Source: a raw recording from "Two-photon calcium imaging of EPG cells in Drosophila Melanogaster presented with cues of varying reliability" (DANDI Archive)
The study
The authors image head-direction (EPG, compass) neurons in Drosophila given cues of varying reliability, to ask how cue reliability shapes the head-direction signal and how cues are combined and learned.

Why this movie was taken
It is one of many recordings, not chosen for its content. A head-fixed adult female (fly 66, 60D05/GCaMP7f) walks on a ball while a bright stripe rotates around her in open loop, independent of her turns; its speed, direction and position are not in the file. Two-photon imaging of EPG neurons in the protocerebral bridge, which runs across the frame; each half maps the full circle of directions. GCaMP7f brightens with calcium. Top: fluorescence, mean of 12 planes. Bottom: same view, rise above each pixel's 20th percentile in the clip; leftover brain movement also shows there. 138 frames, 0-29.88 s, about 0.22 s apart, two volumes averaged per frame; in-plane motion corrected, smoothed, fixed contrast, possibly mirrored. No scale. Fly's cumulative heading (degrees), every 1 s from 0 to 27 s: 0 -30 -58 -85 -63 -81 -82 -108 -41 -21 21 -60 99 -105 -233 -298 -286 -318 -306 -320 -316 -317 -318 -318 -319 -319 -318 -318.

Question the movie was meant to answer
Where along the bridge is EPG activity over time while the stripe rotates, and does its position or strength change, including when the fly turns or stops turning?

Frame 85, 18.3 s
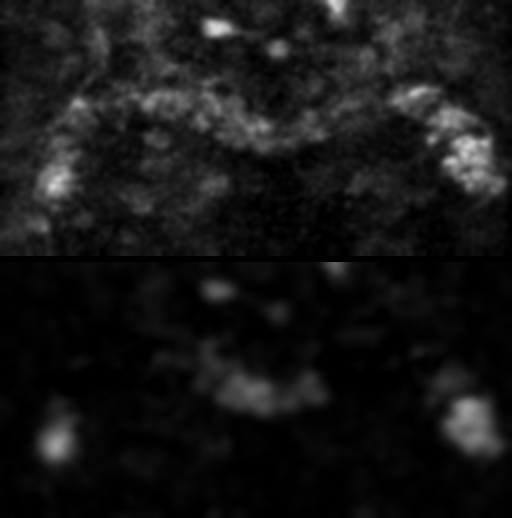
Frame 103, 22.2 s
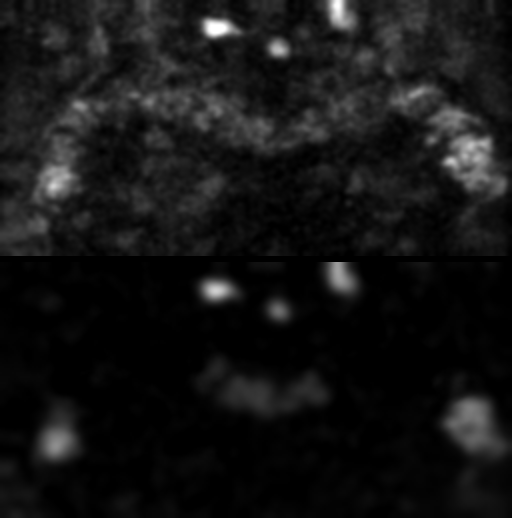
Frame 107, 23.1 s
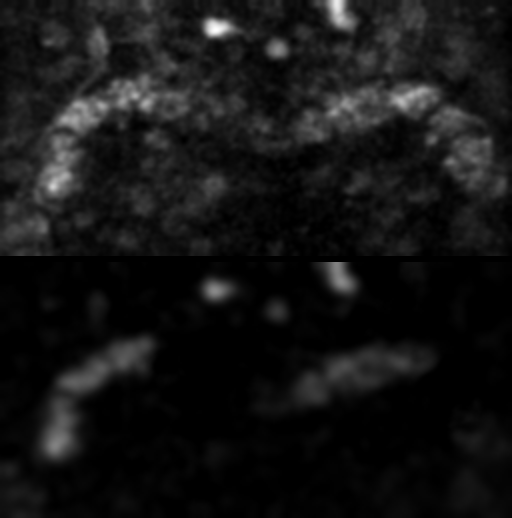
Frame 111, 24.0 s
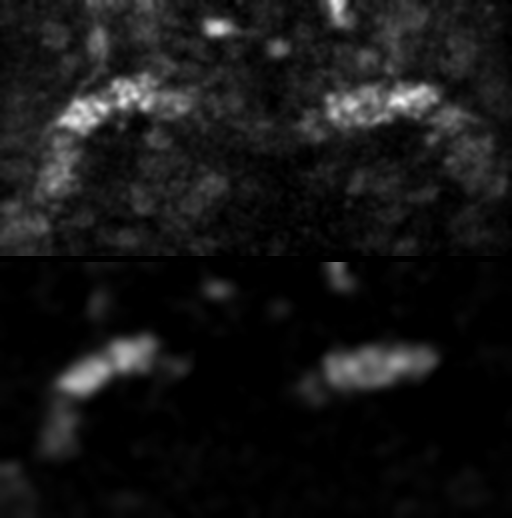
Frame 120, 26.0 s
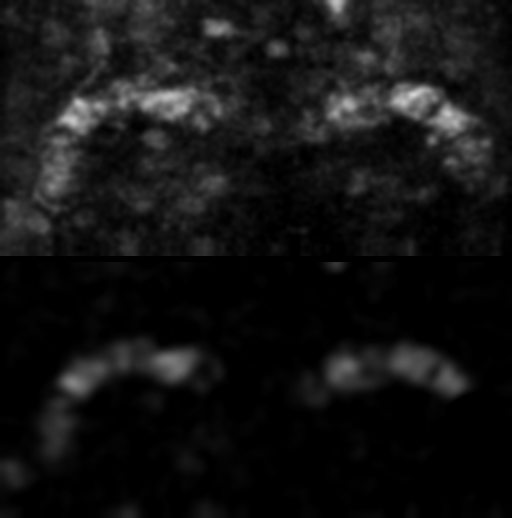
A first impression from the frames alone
Stick-slip compass motion without turning. Seen: the bump holds at the seam from 20.3 to about 22.5 s, then advances one to two glomeruli by 23.1 s and a further one by 24.0 s, with a small backward slip at 23.3 s. Heading samples vary by only a degree or two. Inference: if the stripe moves smoothly, the compass is not following it smoothly. It is held, then released, as expected for an attractor with discrete preferred states, or for visual input that pulls only when the mismatch is large or the stripe is visible. PEN turning input is an unlikely cause.

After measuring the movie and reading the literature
Fly compass pauses, steps, returns while standing
In one recording of one fly that was hardly turning while a bright stripe circled it, the brain activity marking its sense of direction stayed near one place for about four seconds, moved about a third of a turn in two seconds and then went back; the cause is untested because the stripe's position is not recorded.

EPG neurons hold the fly's heading estimate as a bump of activity, seen twice in the protocerebral bridge. When a fly is not turning the bump should rest unless something else, such as a visual cue, moves it.

First, what cannot be tested: the stripe's position is missing, so no claim about cause can be checked directly, and the indirect tests in this movie were negative.

What is seen is one event in one movie. The bump stayed at the map seam from 20.3 to 22.5 s (1.3 deg/s), and near it, with wobble, from 18.3 s. It then moved 109 deg in 1.5 s, or 149 deg with another normalisation. A two-speed fit beats constant speed well beyond simulated noise, in a window chosen afterwards. Both bridge halves moved together and cell bodies outside the bridge changed with it. Heading samples varied under 3 deg from 20.2 s, but 14 deg between 18 and 19 s. The backward slip at 23.3 s is near frame error.

The first reader stopped at 24 s. By 28.4 s the bump was back within about 20 deg of the hold. It was dim on the way, so it may have slid or faded and regrown. "Stick-slip" is therefore incomplete.

A similar, less clean event occurs in 1 of 3 other movies with standing periods, the same fly; 0 of 2 other flies show it.

Could processing have made it? Averaging two volumes blurs 0.22 s and cannot make a four-second hold. The mean of 12 planes could hide depth movement, which was not measured; cell bodies and both halves argue against it. The 30 s excerpt ends during the second hold, so recurrence is unknown.

My leading account, about 0.5, is weak, uneven pull by the stripe. Activity pulses near listed stripe speeds in 2 of 5 movies, but in neither movie of this fly. A 30 deg/s stripe would fit the lag and catch-up, yet not the return, and no better than surrogates. Spontaneous drift is about 0.25. Discrete states are about 0.12: both holds, and a plateau in the fly's other movie, fall at one bridge place, but that movie dwells more elsewhere, and flies in darkness showed no stereotyped resting directions.

Nearest known is Fisher 2022, where the bump commonly fails to follow an open-loop bar accurately. New here is only the timed hold, step and return. Extended Data Fig. 7 of the source may plot such trials.

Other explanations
1. Spontaneous drift or change of internal state unrelated to the stripe (about 0.25). For: falling amplitude, no stripe rate resolved in fly 66. Against: Noorman 2024 finds drift over stops in darkness strongly peaked at zero; the step here is large.
2. Preferred, discrete compass states (about 0.12). For: holds at about 712 and 727 deg, a return there, a brief plateau at 828 deg (24.0-24.4 s), and a plateau in the same fly's other movie at 342-353 deg, which is the same bridge place modulo 360. Against: that movie dwells most at 180-210 deg (29 of 138 frames) and also at about 410-420; no stereotyped resting orientations in darkness. The data cannot say whether single glomeruli were crossed one by one.
3. Brief turns or attempted turns between 1 s samples (about 0.08). For: sparse heading record, none after 27 s. Against: samples change 1-2 deg; the roughly 400 deg turn at 12-15 s was not mirrored by the bump.
4. Imaging artefact such as depth movement (about 0.05). Against: both bridge halves, cell bodies and in-plane registration. Depth was not measured.
Within the leading account: the stripe passing behind the fly or the missing upper panel. Against: the lower row stays lit, and a 60 deg blind zone lasts 2 s at 30 deg/s, less than the roughly 4 s hold.

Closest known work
PMC9729112 (Fisher 2022, opened): nearest. The EPG bump under a constant-speed open-loop bar commonly does not follow it accurately. Same cells and kind of stimulus; differs in ellipsoid body imaging, 18 deg/s, and mutual information as the measure. What is left as new: one timed hold, step and return with almost no turning.
PMC11537979 (Noorman 2024, opened): theory of bumpy landscapes in which a bump sticks and slides; fly data in darkness show no preferred resting orientations. No moving cue.
PMC9286743 (opened): model with discrete attractors, poor integration of slow velocities, smooth-to-jump transition near 90 deg, which it says matches Kim 2017. Model only.
PMC12321575 (source, opened): the bump sometimes follows a shifted cue and sometimes does not.
PMC4704792, PMC7753972, PMC8115876: tried, not available.

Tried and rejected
Stripe rate from velocity, amplitude, phase and dark background: nothing significant in the main movie, although the same amplitude test finds 0.52 Hz and 0.26 Hz in two others. Sine pull toward a rotating stripe: main 0.15 against null 0.30; above null in only 1 of 5 movies (rec_15982085, 96 deg/s). Fixed offset at 31 deg/s: not above null. Amplitude fits near zero rotation rate were discarded, as they probably reflect location-dependent brightness. Slip at 23.3 s: near frame error. Smooth-motion control at 10.4-14.2 s (residual 7 deg) was a turning fly with a brighter bump, so it only partly covers the dim period. Not run: depth movement, hinge test on rec_15982101, rec_15982117 not opened.

